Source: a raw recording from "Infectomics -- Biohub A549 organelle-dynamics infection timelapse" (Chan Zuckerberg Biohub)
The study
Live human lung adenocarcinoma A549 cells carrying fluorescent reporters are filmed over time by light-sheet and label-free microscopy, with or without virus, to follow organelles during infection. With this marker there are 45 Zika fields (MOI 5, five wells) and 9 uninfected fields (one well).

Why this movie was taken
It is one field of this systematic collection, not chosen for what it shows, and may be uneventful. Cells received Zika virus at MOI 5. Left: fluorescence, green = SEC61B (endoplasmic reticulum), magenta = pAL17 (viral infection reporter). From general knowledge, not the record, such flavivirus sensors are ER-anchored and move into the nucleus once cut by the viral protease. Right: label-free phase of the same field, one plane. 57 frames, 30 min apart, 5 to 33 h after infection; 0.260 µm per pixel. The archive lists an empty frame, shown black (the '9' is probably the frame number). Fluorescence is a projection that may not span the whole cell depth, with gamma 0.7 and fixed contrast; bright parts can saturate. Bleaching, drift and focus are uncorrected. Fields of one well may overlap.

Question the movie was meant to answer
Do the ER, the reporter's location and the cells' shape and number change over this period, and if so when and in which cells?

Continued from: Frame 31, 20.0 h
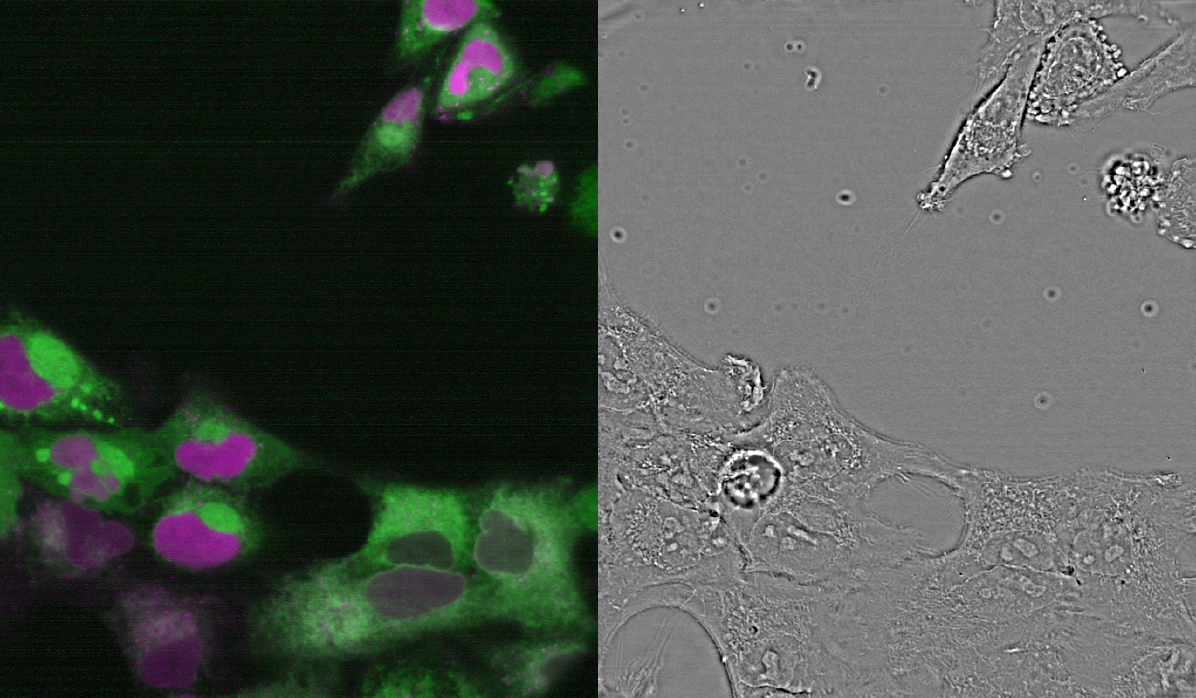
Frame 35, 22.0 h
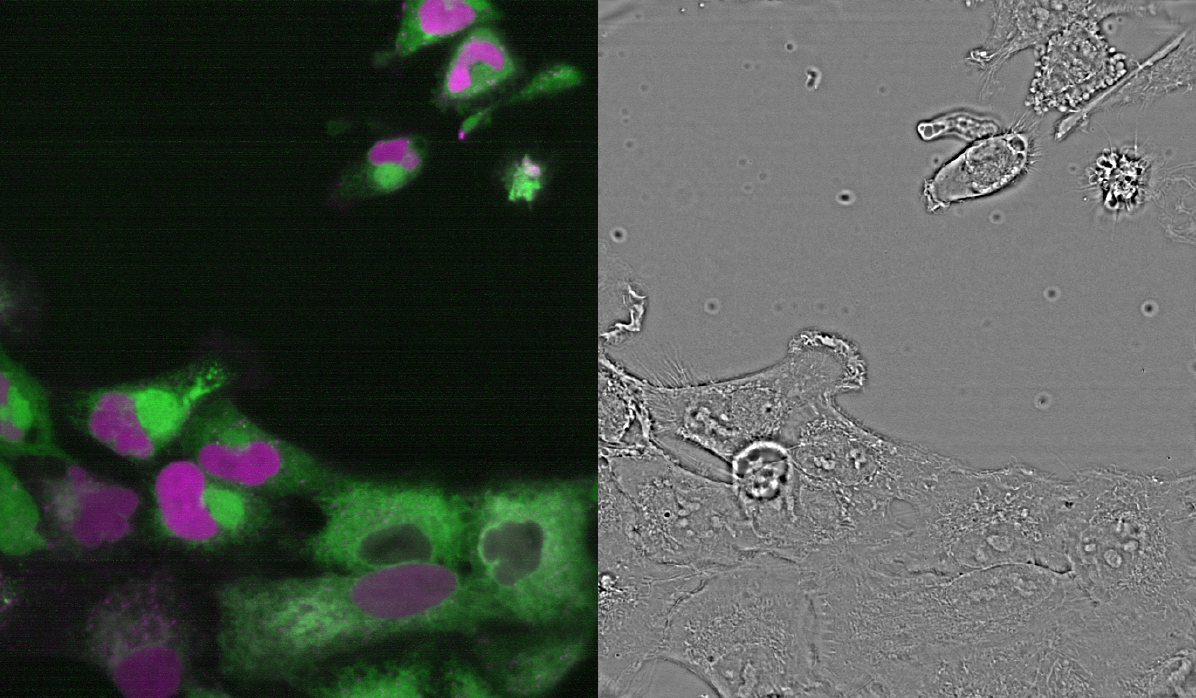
A SEC61B-rich cell, one of those that had so far kept reporter-low nuclei, now shows a probable onset of reporter cleavage. The nucleus of the sheet's lower cell brightens steadily from 20 to 22 h, while the nuclei of the two cells above it stay dark. Its ER remains spread and its nucleus oval, so here the reporter shift precedes visible ER packing. In the daughter pair, the lower nucleus now exceeds most of its cytoplasm, strengthening the case for cleavage there. This staggered timing could reflect later infection or slower protease accumulation.

The candidate's nucleus turns and bends around its compact ER. The left-hand cell advances with its ER mass leading the nucleus and its peripheral foci shifting between dots and streaks, which argues against fixed aggregates.

Thin cytoplasm nearly closes the enclosed gap, though little ER enters. The small upper cell blebs violently from 20.5 to 21.5 h, then smooths and separates by 22 h. The nearby bleb cluster stays shrunken, supporting death.

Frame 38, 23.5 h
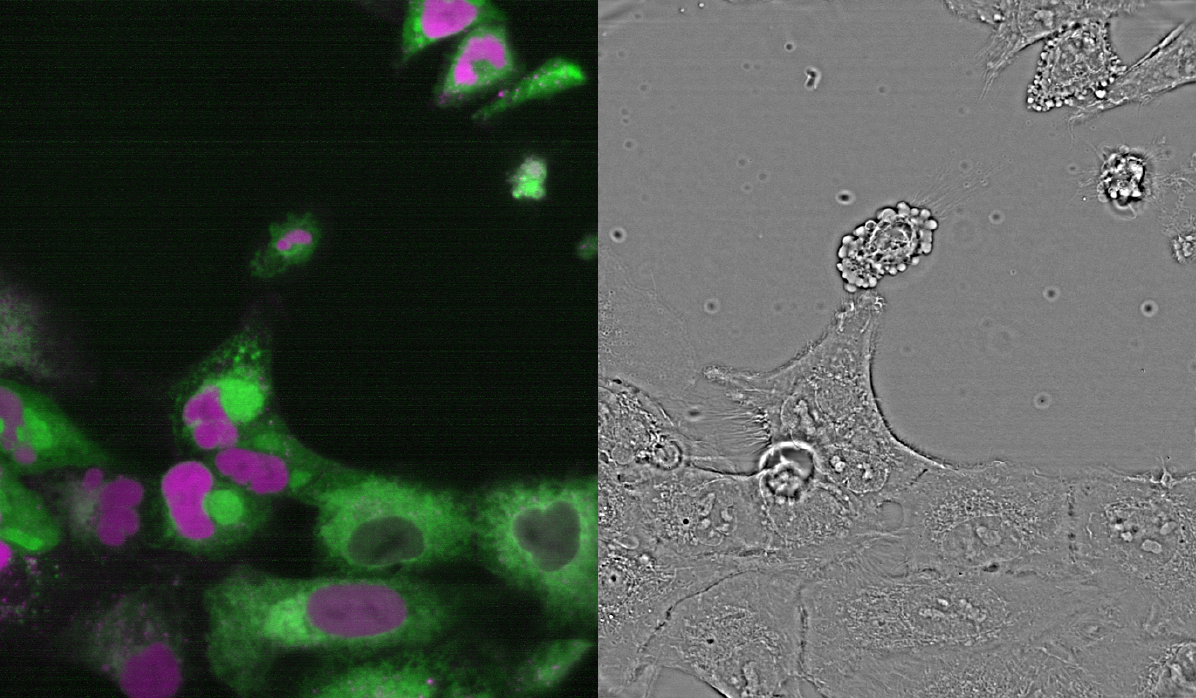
The left-hand cell keeps its polarity despite an ER mass pressed against its nucleus. It swings its front toward the small detached cell and, by 23.5 h, nearly reaches it, so adhesion and protrusion still work. SEC61B foci fill the advancing front, appearing as more discrete, rounded dots by 23 h, while the nucleus becomes deeply lobed beside the ER mass.

The detached cell is faring worse. It blebs around its whole edge from 22.5 h onward, leaving retraction fibres behind, and by 23.5 h its body and two-part nucleus are smaller and its compact ER is no longer distinct. This could be early death, though it recovered from blebbing before, and lifting out of the fluorescence range could look similar.

Both daughters' nuclei now exceed most of their cytoplasm, and the upper one is lobed with a small bud, supporting continued cleavage. In the SEC61B-rich sheet, the lower cell's nucleus gains about a third more reporter by 23 h, reaching roughly twice its 20 h level, then levels off. Denser ER gathers at one side from 22.5 h, possibly the start of packing. The two nuclei above remain low.

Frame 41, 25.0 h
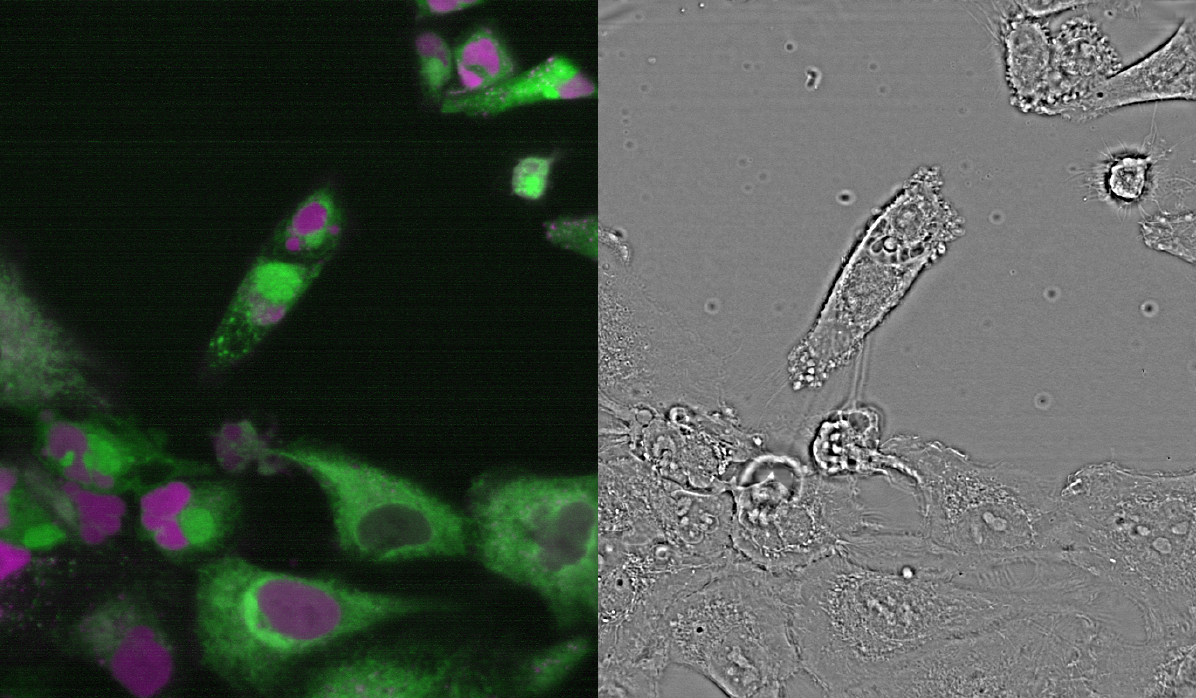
The island's upper reporter-filled cell dies abruptly, very probably by apoptosis. At 23.5 h it still bridges to the SEC61B-rich sheet with an intact oval nucleus; by 24 h it is a cluster of blebs holding separate reporter-positive bodies, as expected if the nucleus fragments. The reporter then fades as the remnant compacts, probably through leakage. Infection may have triggered this, but the candidate, with a larger ER mass and a more bent nucleus, survives, so ER packing alone does not predict when a cell dies.

The foci-bearing left-hand cell releases its attachments and joins the small detached cell in a spindle-shaped pair. Their separate nuclei and ER masses favour close contact, though fusion cannot be excluded. The small cell regains its length and compact ER, so its blebbing at 23.5 h was not terminal.

In the sheet's lower cell, dense ER now forms a crescent against the nucleus, strengthening the idea that packing follows reporter entry. The neighbour bordering the dead cell retracts, but its nucleus stays reporter-low.

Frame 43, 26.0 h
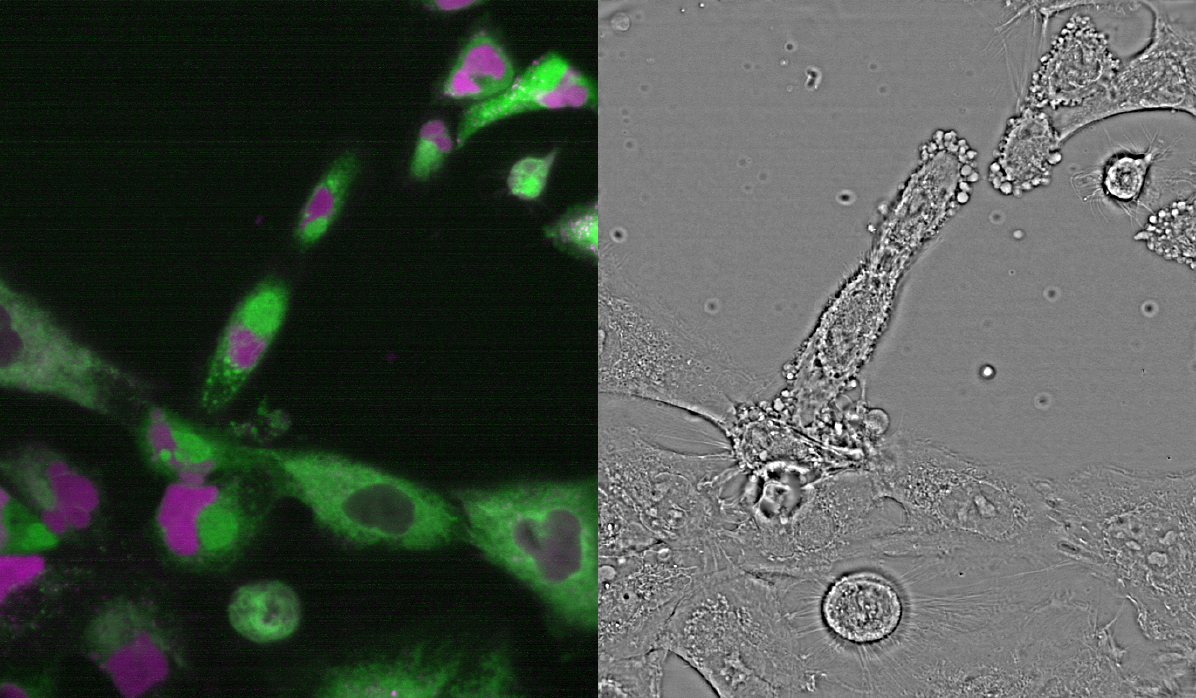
The sheet's lower cell, the late converter, enters mitosis despite probable infection. At 25 h its oval nucleus is filled with reporter. By 25.5 h that pool has emptied into the cytoplasm and the nuclear region looks mottled with SEC61B-poor patches, as expected once the envelope breaks down and chromosomes condense. By 26 h the cell is a sphere on radiating retraction fibres, its ER wrapped around a reporter-poor centre. The rapid release supports a soluble nuclear pool rather than reversed cleavage. The ER crescent outlasts the nuclear reporter at 25.5 h, then is lost in the rounded ER, so its packing may be reversible.

The spindle-shaped pair stretches, and a narrow neck now divides the two cells' ER, making fusion less likely. The foci-bearing cell reaches the dead cell's remnant, which retains SEC61B specks but almost no reporter. A small reporter-filled cell crawls out of the upper-right group, blebbing heavily.

The neighbour that had retracted re-extends, linking with the elongated cell from the left, whose lobed nucleus wraps round ER masses and which has crawled back beside the candidate. The neighbour's nucleus stays reporter-low. The right-hand sheet cell's indented nucleus brightens by about a quarter since 25 h, perhaps the start of cleavage there.

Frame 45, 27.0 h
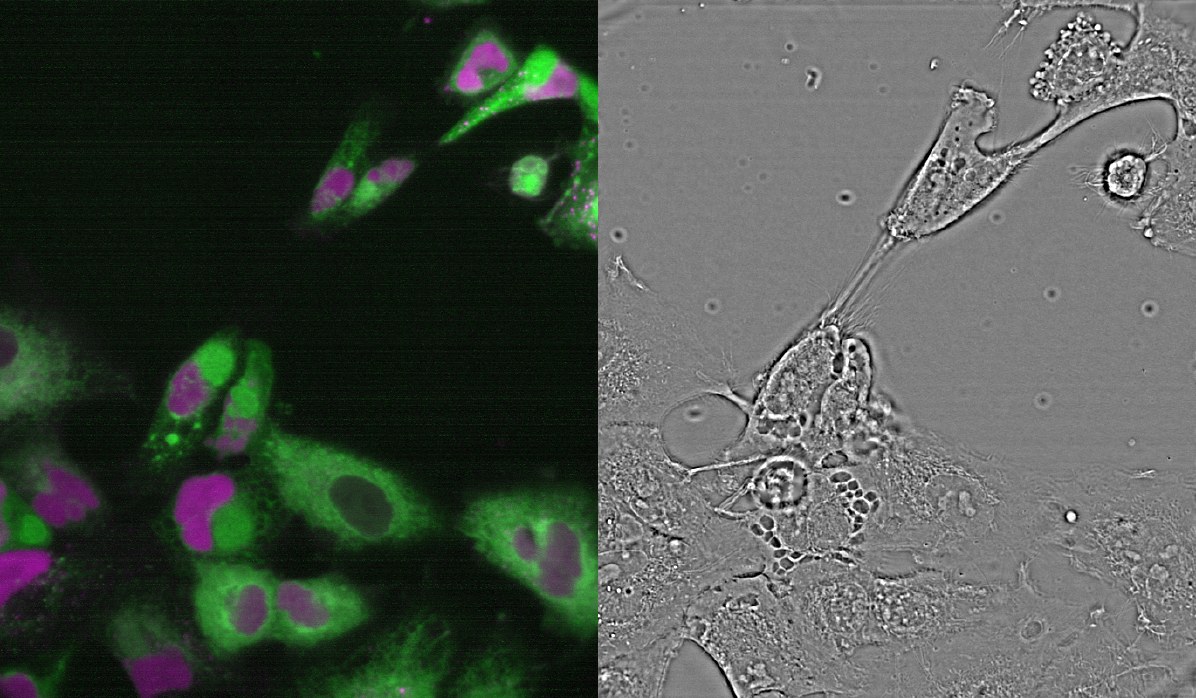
The late-converting sheet cell completes mitosis, so probable infection has not blocked its division. The sphere at 26 h becomes two daughters by 26.5 h, and both are respreading at 27 h with reporter-positive oval nuclei and ER that fills the cytoplasm without a crescent. Reporter returning as envelopes reform supports a soluble, importable pool, already cleaved before division.

Reporter is now clearly entering another SEC61B-rich nucleus. The right-hand sheet cell's lobed nucleus is about 75% brighter than at 25 h, while its left-hand neighbour's stays low, so conversion remains asynchronous.

The candidate now develops a ring of clear, rounded compartments at its periphery, small at 26.5 h and larger at 27 h, with a lacy SEC61B pattern around them. They may be vacuoles like those Zika induces in other work (PMC7508361), although gaps opening along its contracting border could look similar. Its compact ER and bent nucleus persist.

The foci-bearing cell pulls into the island beside the elongated lobed-nucleus cell, leaving only a thin tether to the small detached cell. That cell joins the crawler from the upper-right group, and both lose their blebs by 27 h.

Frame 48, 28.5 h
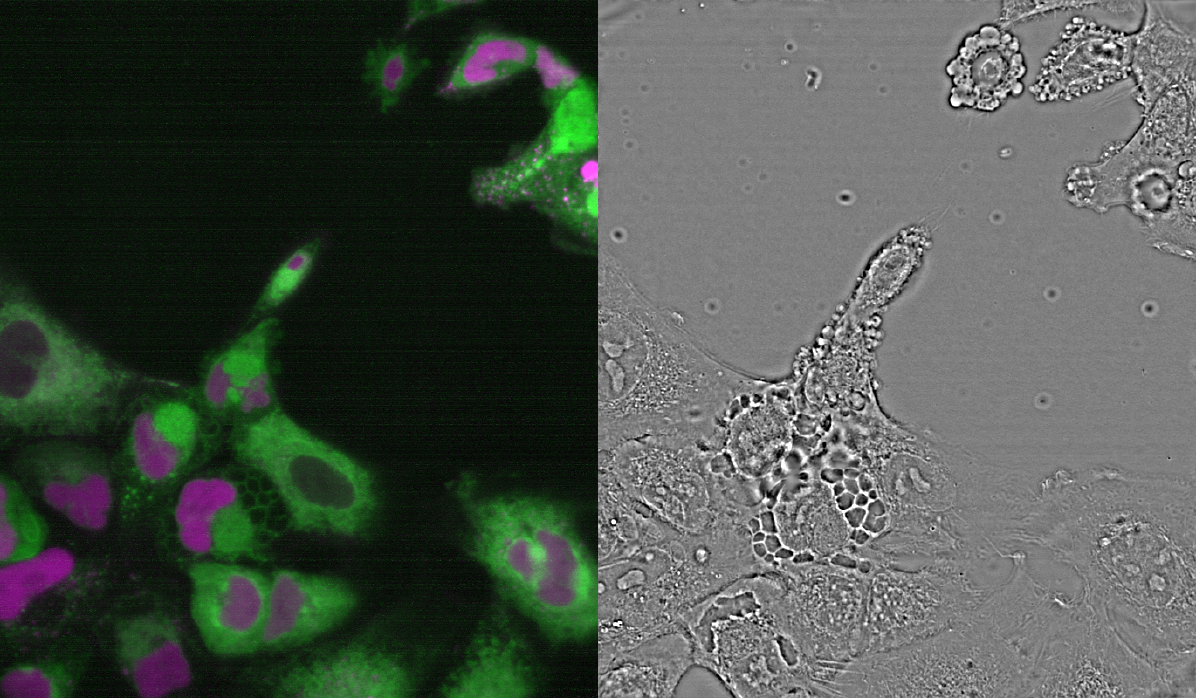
Vacuolation is now spreading through the reporter-filled cells. The candidate's clear compartments enlarge and pack together over 1.5 h, and thin SEC61B-lined walls separate them into a honeycomb. This favours swelling inside the cytoplasm over gaps opening at its border. The walls may be swollen ER or merely cytoplasm squeezed between vacuoles. Similar compartments appear around the foci-bearing cell by 28 h and ring much of it by 28.5 h, so the change follows ER packing in both cells. In other work, Zika causes paraptosis-like vacuolation without caspase activity (PMC7508361), but neither cell has collapsed here.

The small detached cell and the crawler slide past each other, lose the tether and separate by 28 h. The detached cell reaches the upper-right group and shrinks into a ring of large blebs. The crawler, still carrying compact ER, moves to the island and touches the blebbing lobed-nucleus cell, with a much smaller nuclear signal by 28.5 h. Either may be dying, though tilting or recovery remains possible.

The right-hand sheet cell's nucleus has about doubled its reporter since 25 h, and denser ER now gathers in its cleft, possibly early packing; the neighbour beside the candidate keeps its reporter-low nucleus and spread ER.

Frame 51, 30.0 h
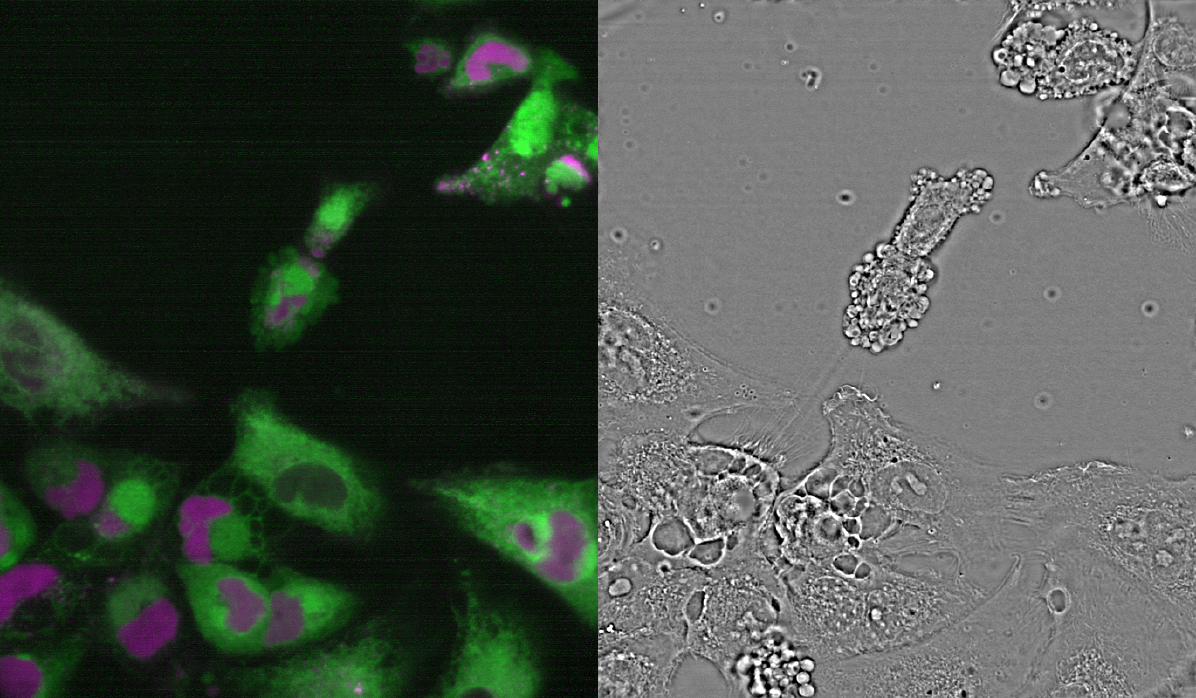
The elongated lobed-nucleus cell lets go of the substrate while its former neighbours' vacuoles swell further. By 29 h it has pulled out of the island alongside the crawler, and by 30 h it is a bleb-covered oval trailing retraction fibres, its reporter-filled lobes still wrapped around a compact ER mass. This suggests contractility outpacing adhesion, as in the small detached cell earlier; death is not established.

In the foci-bearing cell, a few large compartments replace many small ones, probably through swelling or fusion, and its nuclear reporter area shrinks beside the ER mass, perhaps by overlap. SEC61B-lined holes also appear in the upper-right cell with the bright ER mass, so vacuolation extends beyond the island. The small detached cell, now beside the upper-right group, splits its nuclear reporter into several dim bodies amid large blebs, suggesting nuclear fragmentation and probable apoptosis.

The right-hand sheet cell's nucleus keeps gaining reporter and ER fills its cleft, so here too packing follows reporter entry; one late daughter's nucleus dents. The neighbour beside the candidate keeps a reporter-low nucleus. A bleb cluster without clear fluorescence appears at the bottom, origin unknown.

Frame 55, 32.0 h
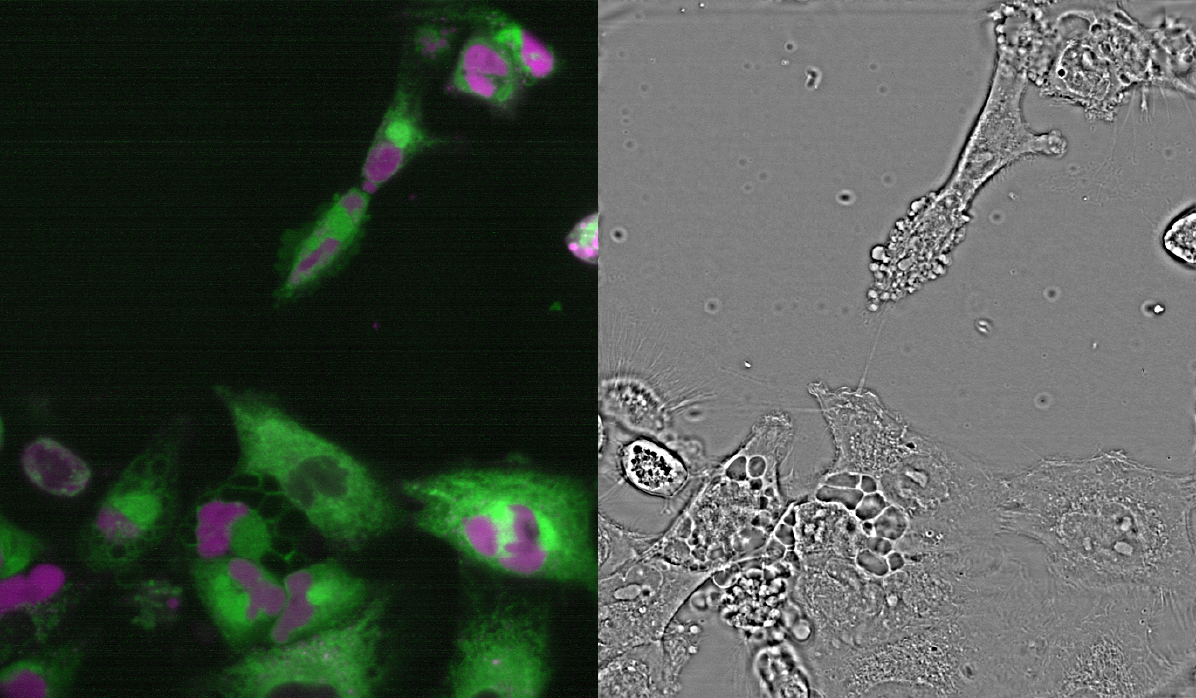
The two daughters of the reporter-rich cell, which took up nuclear reporter together, now die within about 2 h of each other, each abruptly. The upper one, left of the foci-bearing cell, becomes a bleb cluster by 30.5 h as its nuclear reporter breaks up and dims; by 31.5 h it is a smooth, refractile oval, suggesting apoptosis followed by loss of membrane integrity. The lower one, with ER packed beside its nucleus, stays flat through 31.5 h and collapses into blebs by 32 h. Neither was as conspicuously vacuolated as the candidate, which survives with larger compartments, so vacuolation is not a required step toward death here. A fragmented, reporter-bright cell at the right edge is probably dying too.

The crawler regains a smooth outline and oval nucleus and returns to the upper-right group; its shrunken nuclear signal at 28.5 h was therefore not terminal. The small detached cell's reporter stays in dim fragments there, which supports its death.

Both late daughters' nuclei now bend around dense ER, so packing returns after mitosis. The right-hand sheet cell's nucleus, brightening further, straddles its ER mass. The neighbour beside the candidate stays reporter-low. The left SEC61B-positive cell rounds up abruptly by 32 h on long retraction fibres, out of fluorescence range, perhaps through mitotic rounding or detachment.

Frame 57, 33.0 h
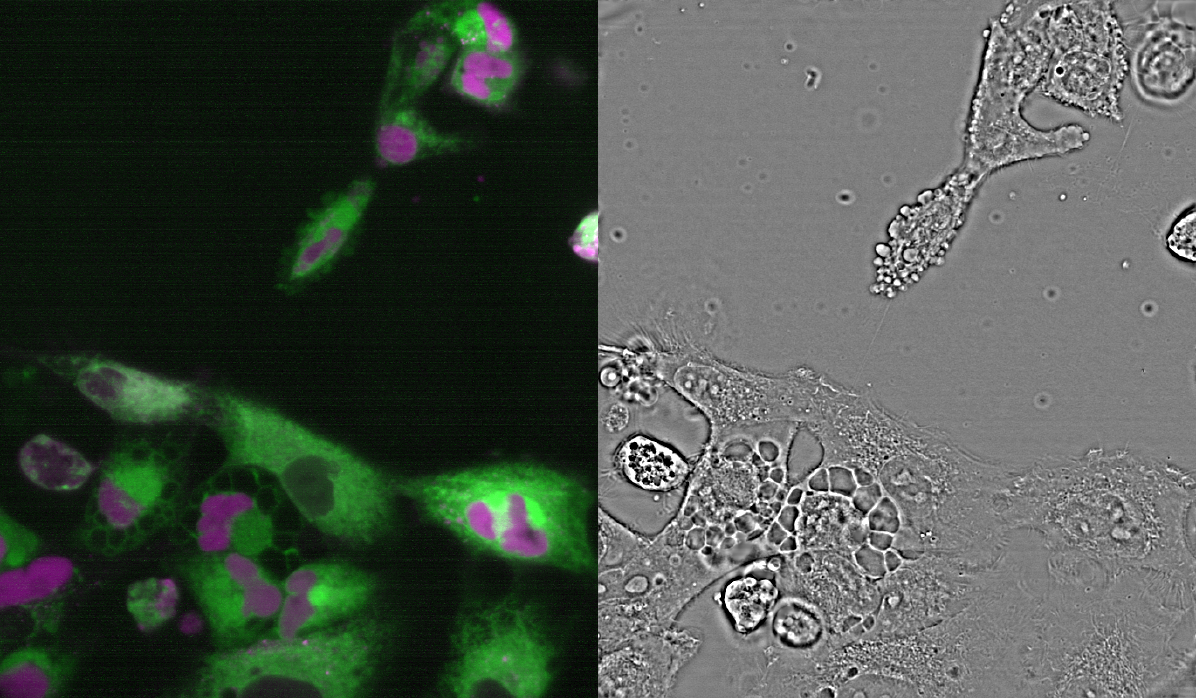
The latest death finishes while the most vacuolated island cells survive to the end of the movie. The daughter that collapsed at 32 h compacts into a smooth, refractile body with clumped SEC61B and reporter, whereas the candidate and foci-bearing cell keep their nuclei, ER masses and SEC61B-lined vacuoles. The foci-bearing cell's vacuoles now surround it, and its nuclear reporter forms a defined area again, so the earlier shrinkage was probably overlap. The right-hand sheet cell's nucleus reaches about four times its 25 h reporter level around a dense ER mass.

Where the left cell had contracted, a flat SEC61B-positive cell with one nucleus appears by 32.5 h and joins the neighbour beside the candidate by 33 h, with a blebbing body beside it at the field edge. It may be the same cell respreading, a daughter or an arrival. Both cells' nuclei stay reporter-low amid spread ER.

Overall, reporter entry, ER packing and then vacuolation or death occur unevenly between cells, consistent with asynchronous infection. Uninfected fields of this experiment start with similar dim nuclear reporter but show no filling nuclei, compact ER masses or vacuole rings, so Zika is the likely cause; single-cell deaths also occur there, so not every death need be viral.

